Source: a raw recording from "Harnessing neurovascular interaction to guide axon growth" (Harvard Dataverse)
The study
The authors grow microvessels from human brain endothelial cells (hCMEC/D3, unlabelled) and GFP-labelled human brain vascular pericytes in collagen/hyaluronan gels inside microfluidic devices, for work on spinal cord repair. No neurons or axons are described in this assay.

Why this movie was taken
It is one of many fields recorded to assess vessel barrier function with and without thrombin. Here the gel is high-hyaluronan, grown without flow to day 5, then perfused at 1 µL/min (per the file name) with 4-kDa FITC-dextran plus 10 U/mL thrombin. Dye is supplied through the gel, outside the vessels. Grey is one 488 nm channel showing both GFP (bright cells) and dextran (diffuse); cells or lumens that exclude dye look dark. Cells and dye are inferred from the paper. It is a single confocal plane, so a field may contain no lumen, and fields from one device may overlap. 29 frames; times are unrecorded, inferred as 1 min apart (about 28 min). Perfusion onset and scale are unknown. This is a compressed export with the authors' contrast; cropping is unknown. Brightness cannot be compared between movies. Frames are not registered: gel or focus drift can shift cells or remove them from the plane; abrupt view changes and horizontal seams are artefacts.

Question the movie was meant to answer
How does the fluorescence inside any vessel lumens and in the surrounding gel behave over time during perfusion with dextran and thrombin?

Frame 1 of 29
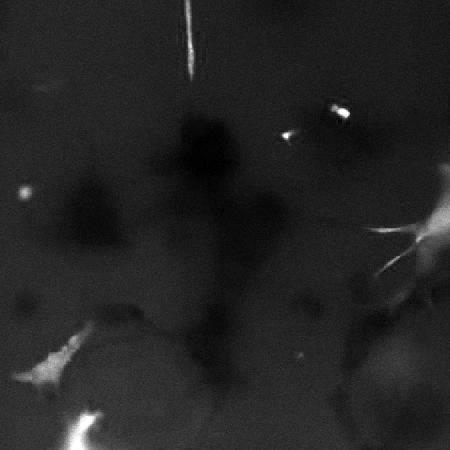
The gel holds two cell types that together model a brain microvessel. Unlabelled hCMEC/D3 endothelial cells can join into tubes sealed by junctions, and GFP-labelled pericytes settle against them and, in vivo, support that barrier. Dextran of 4 kDa is small enough to diffuse through the collagen/hyaluronan, so dye arriving from outside should cross into a lumen only as fast as the endothelium allows. In other endothelia, thrombin activates PAR1, which drives RhoA/ROCK contraction and pulls junctions apart within minutes, so a leaky wall should let the lumen approach the gel's brightness.

At this point the gel is dim but brighter than the dark patches, so some dextran has probably already arrived, although background could contribute. The pericytes are spread and anchored: one sends two thin processes into the matrix, another is a tapered spindle, and a fine straight process crosses the plane elsewhere. The soft dark patches are probably unlabelled endothelial cells or dye-free lumens, some out of focus. Below, the spindle pericyte lies beside a large rounded area with a partial dark edge, and a second such area lies below the branched pericyte. Both could be vessels with endothelial walls, but their interiors are about as grey as the gel, or slightly brighter. They may therefore already contain dye, or simply be gel surrounded by cells. One frame cannot show leakage.

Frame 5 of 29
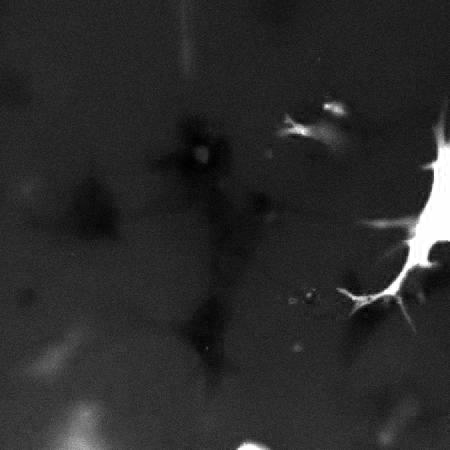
Dextran is probably just beginning to reach this plane. The gel first dims by about a third over two minutes, most likely because depth or background changes, since dye has no reason to leave. It then brightens at each of the next two steps and ends slightly above its starting level.

The pericyte network is probably holding its shape while the imaging plane slides through it. The spindle pericyte, its bright neighbour and the fine straight process all blur in place, while the branched pericyte's body and a curved, forked arm sharpen. That arm was already faintly visible at the start, so these frames do not show it growing or contracting in response to thrombin. It curves along a dark zone, perhaps an endothelial surface the pericyte is contacting.

Thin dark strands link some of the dark patches, including the compact one, and another points toward the pericyte's horizontal process. They were already faintly there in the first frame, so these are existing connections. This favours unlabelled endothelial cells with extensions over dye-free lumens. The bright spot emerging within one patch could be GFP-positive material or a pocket of dye.

The two rounded areas have lost much of their dark edges and still match the gel, weakening the case that they are lumens, and leakage cannot be read yet.

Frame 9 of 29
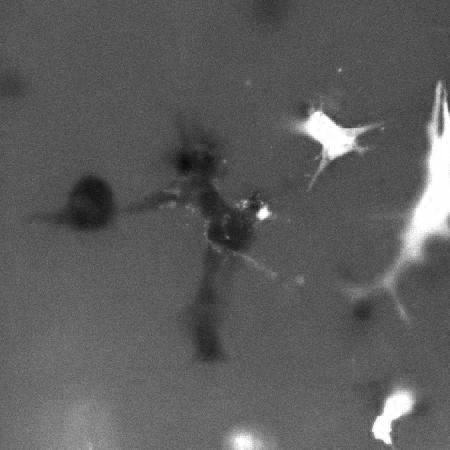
Dextran is now accumulating in the gel. The matrix brightens by nearly equal steps over about four minutes, even far from any bright cell, as expected if small dye spreads through the collagen/hyaluronan, although a change of depth could contribute.

The unlabelled cells remain dark against it, so their membranes probably still exclude dye. One is a compact body joined by a thin strand to a branched cord, which fits endothelial cells linked in a network. No dye-filled channel is visible within the cord. The bright spot in its upper patch briefly outshines the gel, then falls below it while the gel keeps brightening. A lumen equilibrating with the gel should do neither, so the spot is more likely GFP-positive material leaving focus, and this plane offers no lumen in which to test thrombin's effect. The first rounded area brightens with the gel, and a strongly GFP-positive pericyte comes into focus within the former outline of the second, so both are more likely matrix than sealed vessels.

Bright grains and a beaded strand along the cord may be fine pericyte processes, cell fragments or dye bound to surfaces. Many grains hold their positions, so they are probably attached. The upper pericyte's body and processes sharpen as the branched pericyte's arm blurs, which points to continuing focal drift rather than outgrowth or contraction.

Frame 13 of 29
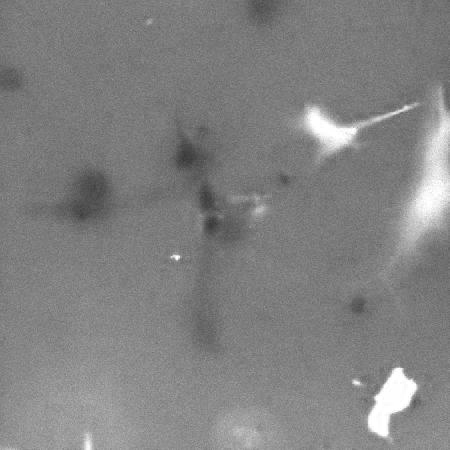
Dextran is still building up throughout the gel, but more slowly: each step is about a quarter to a third smaller than in the preceding minutes, with no plateau. This fits dye supply through the collagen/hyaluronan meeting a gel that is partly filled, though depth or background may also shape the curve.

The endothelial cord and the compact cell beside it now look greyer and softer, and the strand joining them fades. Dye entering the cells could do this, but losing focus explains it better, because light from dye above and below fills in their silhouettes, while the brightest pericyte sharpens and a small GFP-bright fragment appears beside it. A small dark body between cord and upper pericyte also comes into view, and another near the branched pericyte stays distinct, so some unlabelled cells or processes evidently still exclude dextran.

The upper pericyte's one long process seems to extend steadily, but its other processes and body blur at the same time, so the plane is probably following an oblique, existing process rather than catching growth. No rounding or retraction can be attributed to thrombin. Without a recognisable lumen, the rising gel signal reports dye delivery, not barrier leakage.

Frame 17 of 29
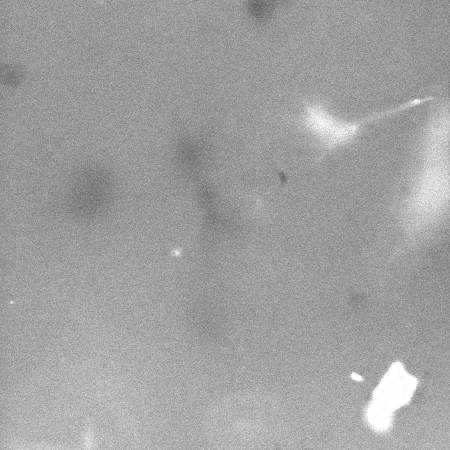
Dextran keeps loading the gel: the matrix brightens at every step without levelling off, while the branched and upper pericytes fade. These opposite trends argue against a simple gain change and fit dye spreading through the collagen/hyaluronan as those cells leave the focal plane. The brightest pericyte is the exception: it stays saturated and keeps its angular outline, only softening at its lower end, so the fading is not a general loss of GFP.

The endothelial cord and compact cell dissolve into broad, faint shadows. A thrombin-opened barrier could let dye erase a dark lumen, but the two fading pericytes and the bright grains beside the cord blur at the same time, so defocus explains the loss better. The small dark body between cord and upper pericyte instead sharpens into a slim, tilted shape and stays dark against brighter gel, so at least this structure, probably a cell or process, still excludes dextran.

The upper pericyte's process dims near the body as its sharpest stretch moves toward the tip, supporting an existing oblique process rather than outgrowth. No pericyte contraction is evident, and no lumen allows leakage to be judged.

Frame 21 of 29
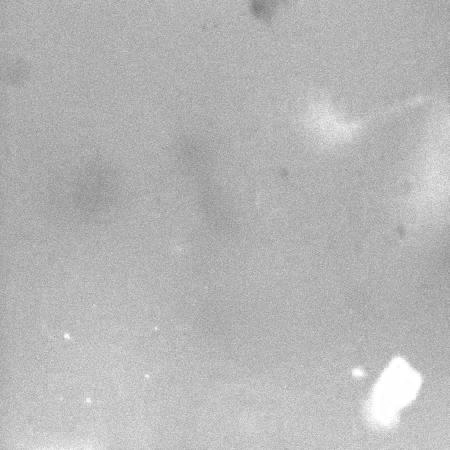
Dextran is still loading the gel: the matrix brightens again without a plateau, though the steps are getting smaller. The lower side remains a little brighter, but by about the same amount as at the start, before most of the dye arrived. Blurred GFP pericytes there or uneven illumination explain that better than a nearby dye source. Small bright points there do not keep the same positions between frames, so they are probably particles or dye aggregates carried in fluid rather than anchored cell fragments. Some fluid may therefore overlie or penetrate that part of the gel.

The upper pericyte's long process now fades along its whole length, tip included, without shortening or its far end pulling back. Thrombin-driven retraction would shorten it, so the process is more likely leaving the focal plane. The slim dark body that had sharpened now fades too, while another, beside the large blurred pericyte, comes into view. Some structures, probably cells or processes, thus still exclude dextran at the new depth.

The endothelial cord is almost lost. Dye entry cannot be ruled out, but its fading alongside the pericyte again favours defocus, and no lumen is available to test leakage.

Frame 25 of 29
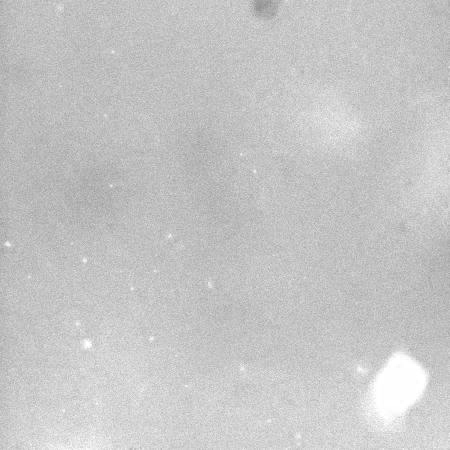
Dextran-containing fluid probably lies close to the plane. Bright particles change position between every pair of frames and, by the last, are scattered over much of the field, including the upper part. A collagen/hyaluronan mesh would probably hinder such movement. Background brightness still rises without a plateau, and some of that rise may come from free dye in this fluid as well as from loading of the gel. Yet the steps keep shrinking as the particles spread, so there is no sign of the plane abruptly entering a much brighter fluid.

The upper pericyte loses its long process in place and fades to a smudge, which fits continued defocus. The brightest pericyte stays roughly where it was but looks rounder as its lower end dims. Thrombin could drive rounding, but the small body beside it fades too and its signal is saturated, so changing depth is the safer reading. The endothelial cord is barely a shadow, whereas a dark body at the upper edge keeps its outline and remains about a fifth darker than the gel, so it probably still excludes dextran. No lumen is identifiable, so leakage remains untested.

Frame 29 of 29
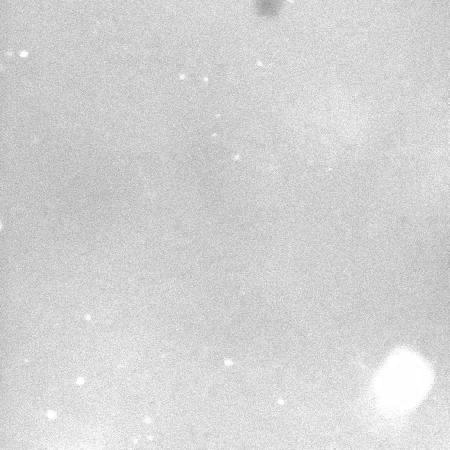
Dextran signal is still rising in the sampled volume as the recording ends, but slowly: the background gains only about a quarter as much per minute as at its fastest. That fits a gel approaching the dye level of its supply, although the export's contrast could also flatten the curve. Bright particles change position in every frame, so dye in nearby fluid probably still contributes alongside dye in the gel.

The brightest pericyte becomes smoother and rounder, but its outline broadens by about a quarter rather than shrinking. Thrombin-driven rounding cannot be excluded, but a bright, saturated cell going out of focus against rising dye would look the same. The small body beside it fades to a faint streak pointing at the pericyte, so it may have been part of a process rather than a separate cell. The upper pericyte and endothelial cord almost vanish in place. The dark body at the upper edge stays over a fifth darker than its surroundings, which fits continued dye exclusion, though it is partly out of view.

Overall, this field shows increasing dye signal around the cells, but with no identifiable lumen it cannot show whether thrombin opened the endothelial barrier.

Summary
In this model, brain endothelial cells form cords or tubes, pericytes anchor around them, and 4-kDa dextran reaches them through the collagen/hyaluronan. A sealed lumen would fill slowly. In other endothelia, thrombin opens junctions through PAR1 and RhoA/ROCK contraction.

Times assume 1 min per frame. From 0 to 2 min the matrix dimmed slightly while the plane slid past spread pericytes. It began to brighten at about 3 min, rising fastest between about 4 and 9 min. By 8 min, a compact dark cell and a branched cord, probably endothelial, excluded dye. Signal kept rising to 28 min without a plateau, but its rate fell to about a quarter of the fastest. Between 12 and 20 min the cord and most pericytes blurred in place, and the upper pericyte's oblique process passed through focus. Isolated mobile bright points appeared from about 14 min, became common after 20 min and then spread across the field, suggesting nearby fluid. By 28 min the cord was nearly gone and the brightest pericyte looked rounder and broader. Defocus explains these changes better than thrombin-driven contraction or dye entry.

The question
Partly. The fluorescence around the cells rises from about 3 min (frame 4) through 8, 16 and 28 min (frames 9, 17 and 29), slowing but not levelling off, as expected for dextran filling the gel. Changing depth, and later overlying fluid, probably contribute, so this is not a clean rate of gel loading. In two high-hyaluronan fields recorded without thrombin on another day, the matrix also rose and slowed, reaching a near-plateau, so loading of this kind does not need thrombin.

Lumen fluorescence is not answered. The two rounded areas of frame 1 lose their edges; the first brightens with the matrix, and a pericyte comes into focus within the outline of the second. The cord in frame 9 shows no channel, and the bright spot in its upper patch outshone the gel and then fell below it, unlike a lumen filling from the gel. The cord's later greying coincides with blurring pericytes, so it is not evidence of leakage. Thrombin's effect would also need a matched field with a visible lumen, with and without thrombin.

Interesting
1. At 8 min, bright grains and a beaded strand lie along the endothelial cord, and many of the grains hold their positions. They could be fine pericyte contacts, pericyte fragments or vesicles, or dextran held at the cell surface. Their location is clear, their identity uncertain. Imaging before dextran, with a spectrally separate dye and a pericyte membrane label, would separate these.

2. A thin dye-excluding strand bridges the compact dark cell and the cord. It is faint at the start, continuous at 8 min, and fades with both by about 12 min. The cell is therefore probably already joined to the network, and nothing shows the link forming or breaking. I am fairly confident of the bridge but not of its nature: an endothelial process, or part of an unlabelled neighbour. Labelled endothelial cells followed in z-stacks before perfusion, with VE-cadherin staining afterwards, would test it.

3. The late mobile particles and continuing focal drift could mean that fluid is opening paths through the gel, or that the hyaluronan-rich matrix is swelling. Stage drift and particles in overlying fluid are at least as likely. In the two fields without thrombin, moving particles also occur, mostly in a brighter zone along one side that looks like supply fluid, so they need not be a thrombin effect; confidence is low. Fixed beads in the gel, sized tracer beads and cell-free gels, with and without thrombin, would test this.

